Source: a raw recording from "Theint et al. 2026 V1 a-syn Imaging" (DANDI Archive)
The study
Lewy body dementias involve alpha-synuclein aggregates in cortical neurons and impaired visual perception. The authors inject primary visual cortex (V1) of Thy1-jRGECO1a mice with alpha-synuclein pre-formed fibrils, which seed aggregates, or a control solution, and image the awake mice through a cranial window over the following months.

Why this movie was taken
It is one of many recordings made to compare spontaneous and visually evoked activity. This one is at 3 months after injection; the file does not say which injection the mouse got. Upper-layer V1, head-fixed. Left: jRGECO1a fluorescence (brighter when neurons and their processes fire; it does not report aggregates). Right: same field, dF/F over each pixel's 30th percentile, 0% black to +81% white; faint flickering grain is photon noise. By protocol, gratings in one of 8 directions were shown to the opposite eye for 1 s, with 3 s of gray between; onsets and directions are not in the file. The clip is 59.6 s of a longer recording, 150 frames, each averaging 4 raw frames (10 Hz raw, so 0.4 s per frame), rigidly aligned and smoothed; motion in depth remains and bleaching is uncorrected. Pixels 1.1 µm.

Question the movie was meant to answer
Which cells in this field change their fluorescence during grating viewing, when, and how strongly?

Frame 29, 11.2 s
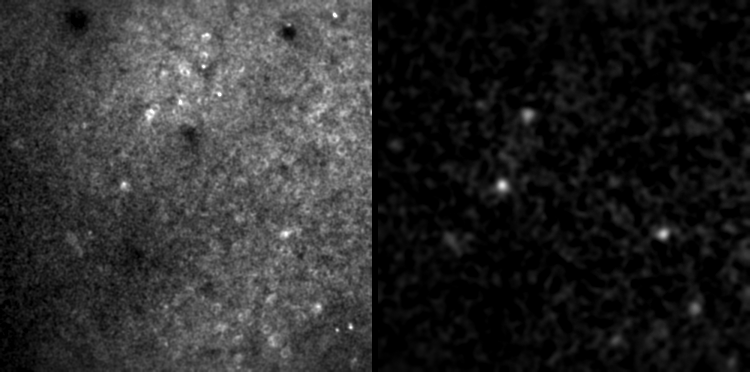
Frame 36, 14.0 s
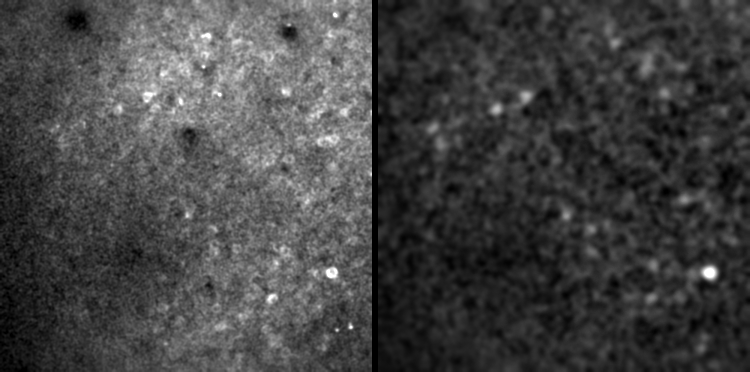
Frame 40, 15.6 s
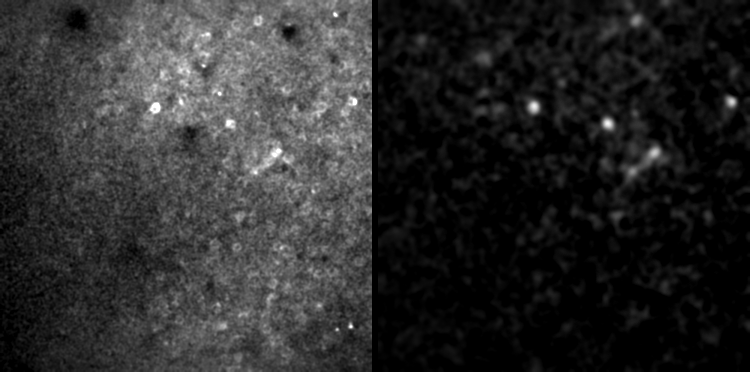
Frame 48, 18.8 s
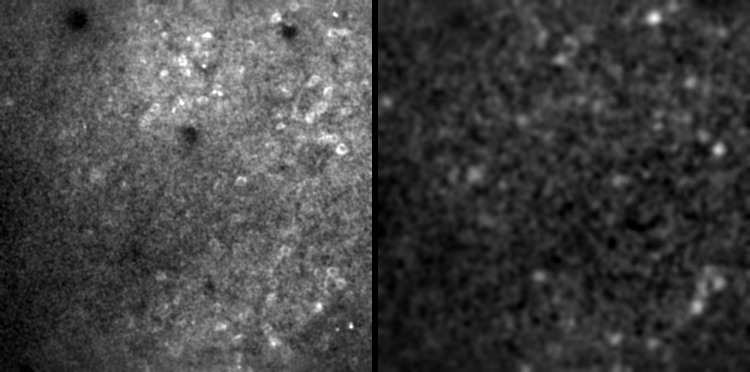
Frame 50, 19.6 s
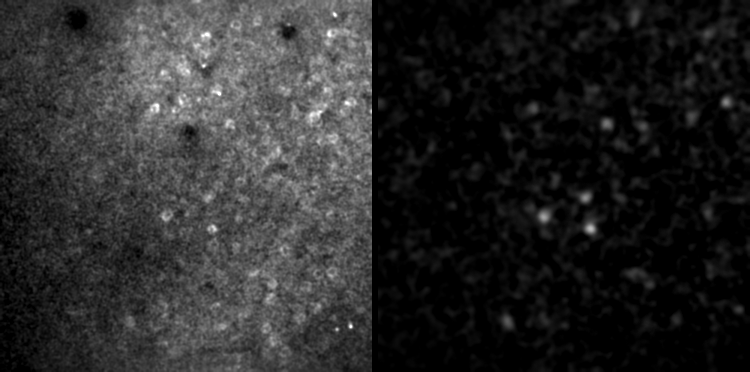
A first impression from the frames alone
A lasting ensemble often peaks one frame before the grating-locked response, then collapses as other cells take over. Seen: largely the same somata rise together near 6.0, 25.2, 34.0, 38.0, 42.0 and 48.8 s, with mean pairwise correlation 0.51 in the summary. Four of these peaks (6.0, 34.0, 38.0, 42.0 s) fall at the same point of the 4 s cycle, one 0.4 s frame before the selective cells come on. Three are in consecutive cycles, exactly 4.0 s apart. At 26.0 s the lead cell is still bright in that same frame and is lost in the next. The notes read this as gray-period firing cut off by the grating. The phase alignment leaves three explanations: spontaneous firing truncated by the stimulus, build-up entrained by a regular stimulus (anticipation), or a very transient grating-onset response if true onset is about 2.0 s modulo 4. Build-up from 40.4 s and from 24.0 s, well before onset, argues against a pure onset response. The peaks at 25.2 and 48.8 s show that the group also fires off-phase. An ensemble that alternates with the visual response would matter directly for comparing spontaneous and evoked activity.

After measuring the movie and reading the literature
A recurring gray-screen cell group, weaker during gratings
In an awake mouse watching gratings every 4 seconds, about eight brain cells repeatedly fired together, mostly in the gray pauses and less during the gratings, a pattern that many other cells in this field and in a second field of the same mouse also show.

What could not be tested comes first: grating onsets are not recorded, timing was never varied, and no gray-only movie of this field was available. Cause and mechanism are therefore open.

The reader noticed about eight cells that fire together, often just before the cells that answer the gratings. The group is real. Its members correlate at 0.51 after the shared signal is removed, and at 0.39 without the biggest burst, against at most 0.13 for random neighbours. Picking members from one frame and testing on the rest recovers the same bursts, and so does blind clustering.

The schedule can be inferred from cells that switch on sharply at 2.4 s of each 4 s cycle for about 1.2 s. Four of the six bursts named peak one frame earlier. No burst of eight starts during the four frames from inferred onset, and after correcting for indicator decay all 8 cells are less active there. But the two largest bursts are off-phase, and the strictest test, rotating the intact trace, gives only p = 0.013 to 0.10 depending on the assumed decay.

'Collapse' is too strong. The group keeps 0.49-0.86 of its signal in the next frame, more than grating cells keep when their response ends (0.19-0.50), and its estimated activity falls to about a third, not to zero. Its level does not predict the size of the visual response, so 'other cells take over' describes timing only.

Nor is the pattern special to this group. When cells are classed on half the cycles and tested on the rest, 50 of 55 and 54 of 59 gray-type cells fall again at onset here, and 37 of 41 and 46 of 53 in a second field of the same mouse. A first, larger count was biased by how I had removed the sharp cells; over all 105 cells, 73 fall and the rotation p is 0.10. In another mouse the effect vanishes without surround subtraction, and in a third the onset could not be fixed. So one mouse is clearly counted.

The best account is gray-period firing, partly in an ensemble, that is lowered during gratings (about 70%). Chance alignment is the main rival. Frame averaging limits timing to 0.4 s, and the clip has only 15 cycles.

This is a known kind of activity. Stimulus-inhibited, ramp-up cells are described in mouse visual cortex and attributed to relaxation after the stimulus (PMC13496207). V1 ramps before gratings exist without training (PMC10849505), and cells tuned to inter-stimulus periods occur in V1 ensemble recordings (PMC8376248). The source paper could not be opened, and the injection is unknown, so nothing here bears on synuclein.

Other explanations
(1) Spontaneous bursts aligned by chance. For: 6-8 bursts only, two largest off-phase, rotation p up to 0.10, three of four aligned peaks consecutive. Against: 0 of 8 burst starts in index 6-9, shuffle p <= 0.0008, survives without the 25.2 s cycle. About 17%. It may well explain which bursts occur, with the grating only lowering them.
(2) Anticipation of a regular stimulus. For: 3 of 8 burst starts at index 5. Against: bursts also start at index 0-4 (5 of 8); in the second field gray cells peak well before onset and then level off. No jitter or omission. About 5%.
(3) Labels swapped (broad cells grating-driven, sharp cells OFF responses), which includes the onset-response reading. Against: the broad rise lasts about 2 s, longer than a 1 s grating; the sharp one about 1.2 s. Onsets not recorded. About 5%.
(4) Motion in depth, neuropil or processing. Against: checks. For: focus r = -0.38 with the group. About 3%.
(5) Running or arousal driving the bursts: not recorded, untested; compatible with the best explanation.

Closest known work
Nearest: PMC13496207 (opened, passages). Mouse layer 2/3, medial visual and parietal cortex: stimulus-inhibited (ramp-up) and stimulus-activated (ramp-down) cells; 17-43% of visual excitatory cells stimulus-inhibited across paradigms; ramps in naive animals, read as relaxation after the stimulus, not prediction. Same: opposed classes, rise through gray, fall at stimulus. Differs: audiovisual 0.2 s stimuli, other area, averages and not one recurring ensemble.
PMC10849505 (opened, passages): in V1 layer 2/3 a population ramps towards the end of an 800 ms gray period, at baseline and unchanged by training. Differs: short gray, sequence learning.
PMC8376248 (opened, passages): recurring V1 ensembles during gratings; a supplementary caption marks neurons tuned to interstimulus periods. Differs: weeks-long stability; no fall at onset in the passages read.
PMC8643497 (opened, passages): fibril-seeded mice, somatosensory cortex, correlation raised only during whisking.
PMC7138610: seen only in search.
Left as new: only that the interstimulus cells here include one recurring, correlated ensemble, in one clip of one mouse.

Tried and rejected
Shared brightness flicker as cause: frame median r = 0.22 with the ensemble, members still correlate after population regression. Motion or focus: not sufficient, though focus dips in the two biggest bursts. Surround subtraction: not the cause here, but it may be in rec_16236309. Competition between ensemble and evoked cells: none found, 15 cycles, low power. Faster than normal decay at onset: not found. Biased 88-cell test replaced by the held-out test. The 5-month movie of this mouse is a different field, so not a test of the group. Positive control: the phase test finds 26 of 120 ROIs here and 1 and 0 in no-grating movies.
Could processing have made it? Averaging 4 raw frames and 1 px smoothing blur time to 0.4 s, so 'one frame before' may be anything from about 0 to 0.8 s, and the true decay at onset cannot be resolved. The 30th-percentile dF/F panel was not used for traces. The 59.6 s excerpt gives only 15 cycles, so it may over-represent three consecutive aligned bursts. None of these makes distant somata fire together.

